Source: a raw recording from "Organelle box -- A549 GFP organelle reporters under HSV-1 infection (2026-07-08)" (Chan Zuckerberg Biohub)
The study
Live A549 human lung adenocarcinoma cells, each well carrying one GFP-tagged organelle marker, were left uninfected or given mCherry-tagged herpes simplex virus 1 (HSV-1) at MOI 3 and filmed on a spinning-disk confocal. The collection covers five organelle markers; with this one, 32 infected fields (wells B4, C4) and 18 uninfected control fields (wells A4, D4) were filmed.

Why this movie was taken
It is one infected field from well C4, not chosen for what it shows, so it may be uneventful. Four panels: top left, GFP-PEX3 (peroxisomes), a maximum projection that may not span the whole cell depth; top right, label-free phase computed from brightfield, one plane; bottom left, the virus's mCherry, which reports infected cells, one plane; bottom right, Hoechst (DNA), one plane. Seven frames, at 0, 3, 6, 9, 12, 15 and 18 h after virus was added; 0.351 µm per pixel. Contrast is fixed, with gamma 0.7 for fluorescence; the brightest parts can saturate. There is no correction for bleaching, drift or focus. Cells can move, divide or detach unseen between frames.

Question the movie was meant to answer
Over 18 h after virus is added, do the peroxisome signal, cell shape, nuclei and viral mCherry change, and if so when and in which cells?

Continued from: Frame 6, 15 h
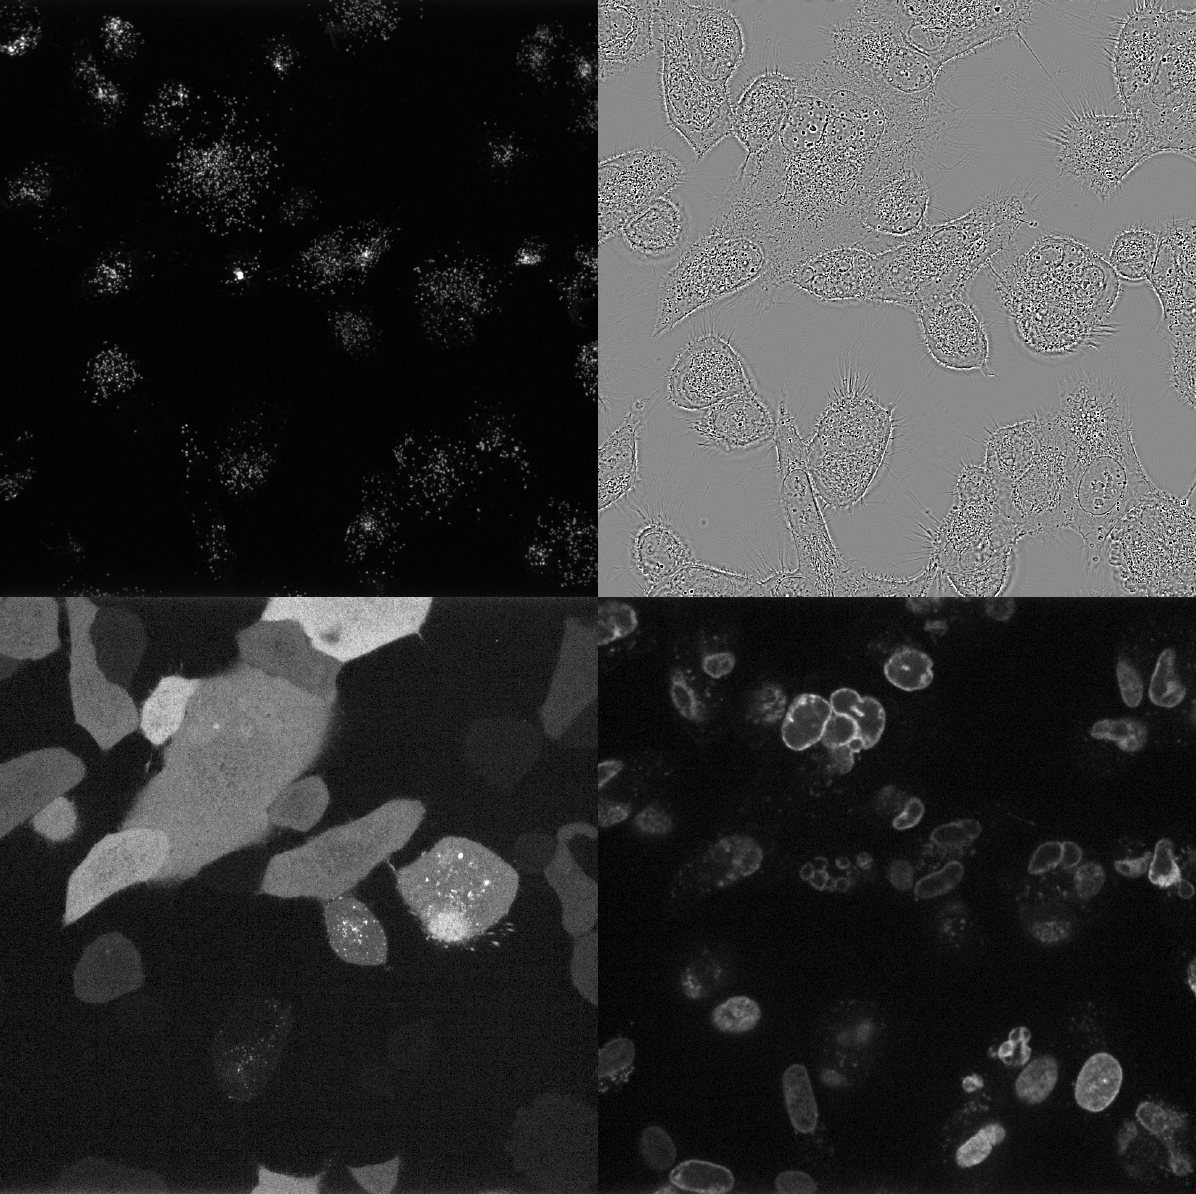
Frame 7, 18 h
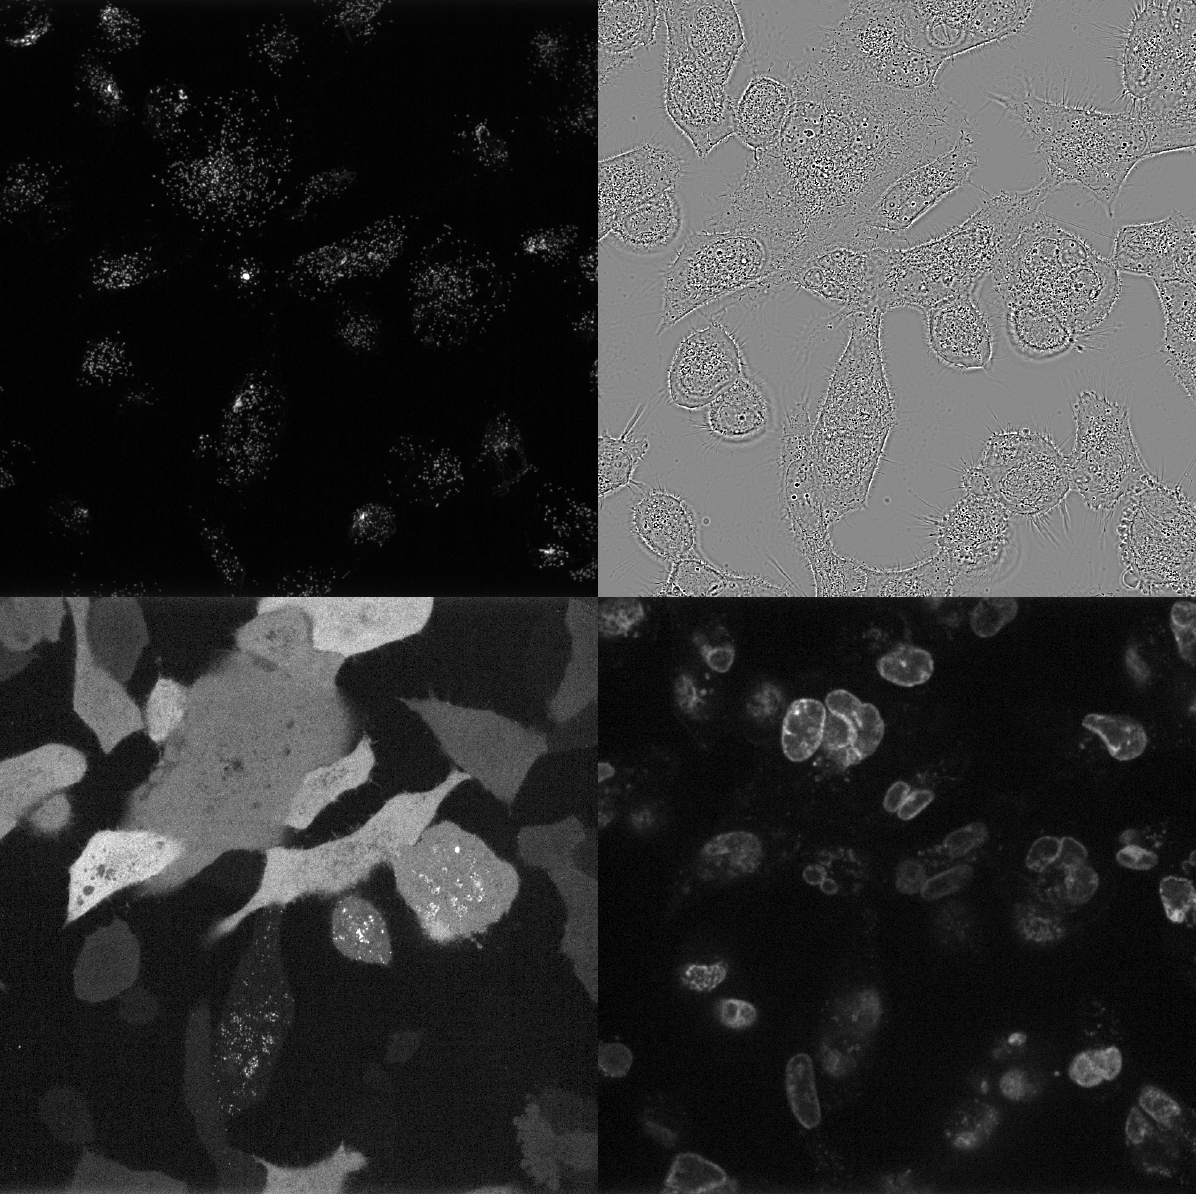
HSV-1 gene expression is still moving into late starters, while the earliest infected cells level off. Viral mCherry has more than doubled in the small cell beside the binucleate cell and risen about five-fold in a spreading cell that was barely detectable at 15 h, whose nucleus now has a bright rim. In a newly rounded, faintly positive cell, a nucleus that was textured at 15 h now has a rim around dark cavities, again suggesting that remodelling begins while the reporter is low.

The binucleate, tapered and upper-edge cells have each slipped by about 10%, consistent with a plateau, and the crescent cell's cap has dimmed by about 20%, perhaps through leakage or rounding out of plane. The spindle-shaped cell at the tip of the binucleate cell, now among the brightest, contains mCherry-excluding vacuoles that suggest late stress. The central spindle cell has doubled its mCherry yet extended processes, so rising infection does not always mean retraction.

The ovoid cell has gained many specks with little diffuse mCherry, favouring uptake or lysosomal build-up over viral assembly. Peroxisomes remain discrete; bright juxtanuclear clumps in some cells could be overlap in the projection. Their PEX3 signal per cell is down by more than half since 0 h, about twice the fall in uninfected fields, through dimmer dots more than fewer ones. Halted host protein synthesis, bleaching, or peroxisomes lying above the imaged depth in rounded cells could explain it.

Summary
HSV-1 takes over these A549 cells one at a time: its DNA enters the nucleus, viral genes switch on, and replication compartments probably push host chromatin against the envelope. At 0-3 h no cell showed viral mCherry, although some already had mitotic or nuclear defects. At 6 h two cells were faintly positive: one had a nucleus reduced to a Hoechst rim, and a large binucleate cell had dark cavities in one nucleus. By 9 h about a quarter of cells were positive, and the binucleate cell's second nucleus had also marginated. From 12 to 18 h mCherry rose steeply in late starters, while the earliest cells slowed and levelled off. The monolayer opened into islands of retracted or rounded cells: bare gaps grew from about 10% of the field at 3 h to a quarter at 9 h and a third by 15-18 h, while three uninfected fields filled in and gained nuclei. The binucleate cell stayed spread and one spindle-shaped cell extended processes. By 18 h most cells were positive at very different levels, and few nuclei kept their interphase texture. Peroxisomes, marked by PEX3, remained discrete dots, often spread more widely through strongly positive cells, but grew dimmer.

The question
Largely answered, except for the cause of the peroxisome change. Viral mCherry clearly changes: absent at 0-3 h, in two cells at 6 h, about a quarter at 9 h, over half at 12 h and most by 15-18 h. Nuclei change in step with infection, most convincingly in the first positive cell (6 h) and the binucleate cell (6-15 h). Cells retract from 6-9 h, before many show mCherry; the same happened in two other infected fields and in none of three uninfected ones, so infection of the well is the likely cause. Peroxisomes do not visibly fragment, but PEX3 signal per cell falls by about 40% by 9 h and 55% by 18 h, against about 2-11% and 25-32% in uninfected fields; two other infected fields agree. The dots stay sharp and nearly as numerous per cell, so they dim more than they disappear. Some dimming is shared with controls, probably from bleaching or dilution by division. The extra fall could reflect host shutoff or incomplete depth in rounded cells, and it does not track a cell's mCherry. HSV-1 is reported to increase peroxisome biogenesis (PMC9366835); this field shows no rise.

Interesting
1. Nuclei remodel while mCherry is still faint (two cells at 6 h; a newly rounded cell at 18 h). Replication may outpace reporter build-up, though stress also produces rims. Moderately sure. Test: label ICP8 or viral DNA, image every 15 minutes, and block replication with acyclovir.

2. Two rounded cells and an ovoid cell accumulate mCherry specks (9-18 h), the ovoid one with little diffuse signal. Specks also occur in another infected field, are essentially absent from uninfected ones, and do not coincide with peroxisomes or Hoechst granules. They may be engulfed infected-cell debris, or viral protein in lysosomes or assembly sites. The specks are clear; their identity is a guess. Test: stain LAMP1 and capsid, and mix mCherry-infected cells with differently labelled uninfected ones.

3. Cells retract and lose PEX3 signal by 9 h, many before detectable mCherry. Undetected early infection or signals from infected neighbours could explain it; light and Hoechst stress alone is unlikely, because uninfected Hoechst-stained fields stay spread. Both changes are clear; their cause is not. Test: compare UV-inactivated virus and conditioned medium, measure GFP-PEX3 through the full cell depth, and compare a virus lacking the vhs shutoff protein.

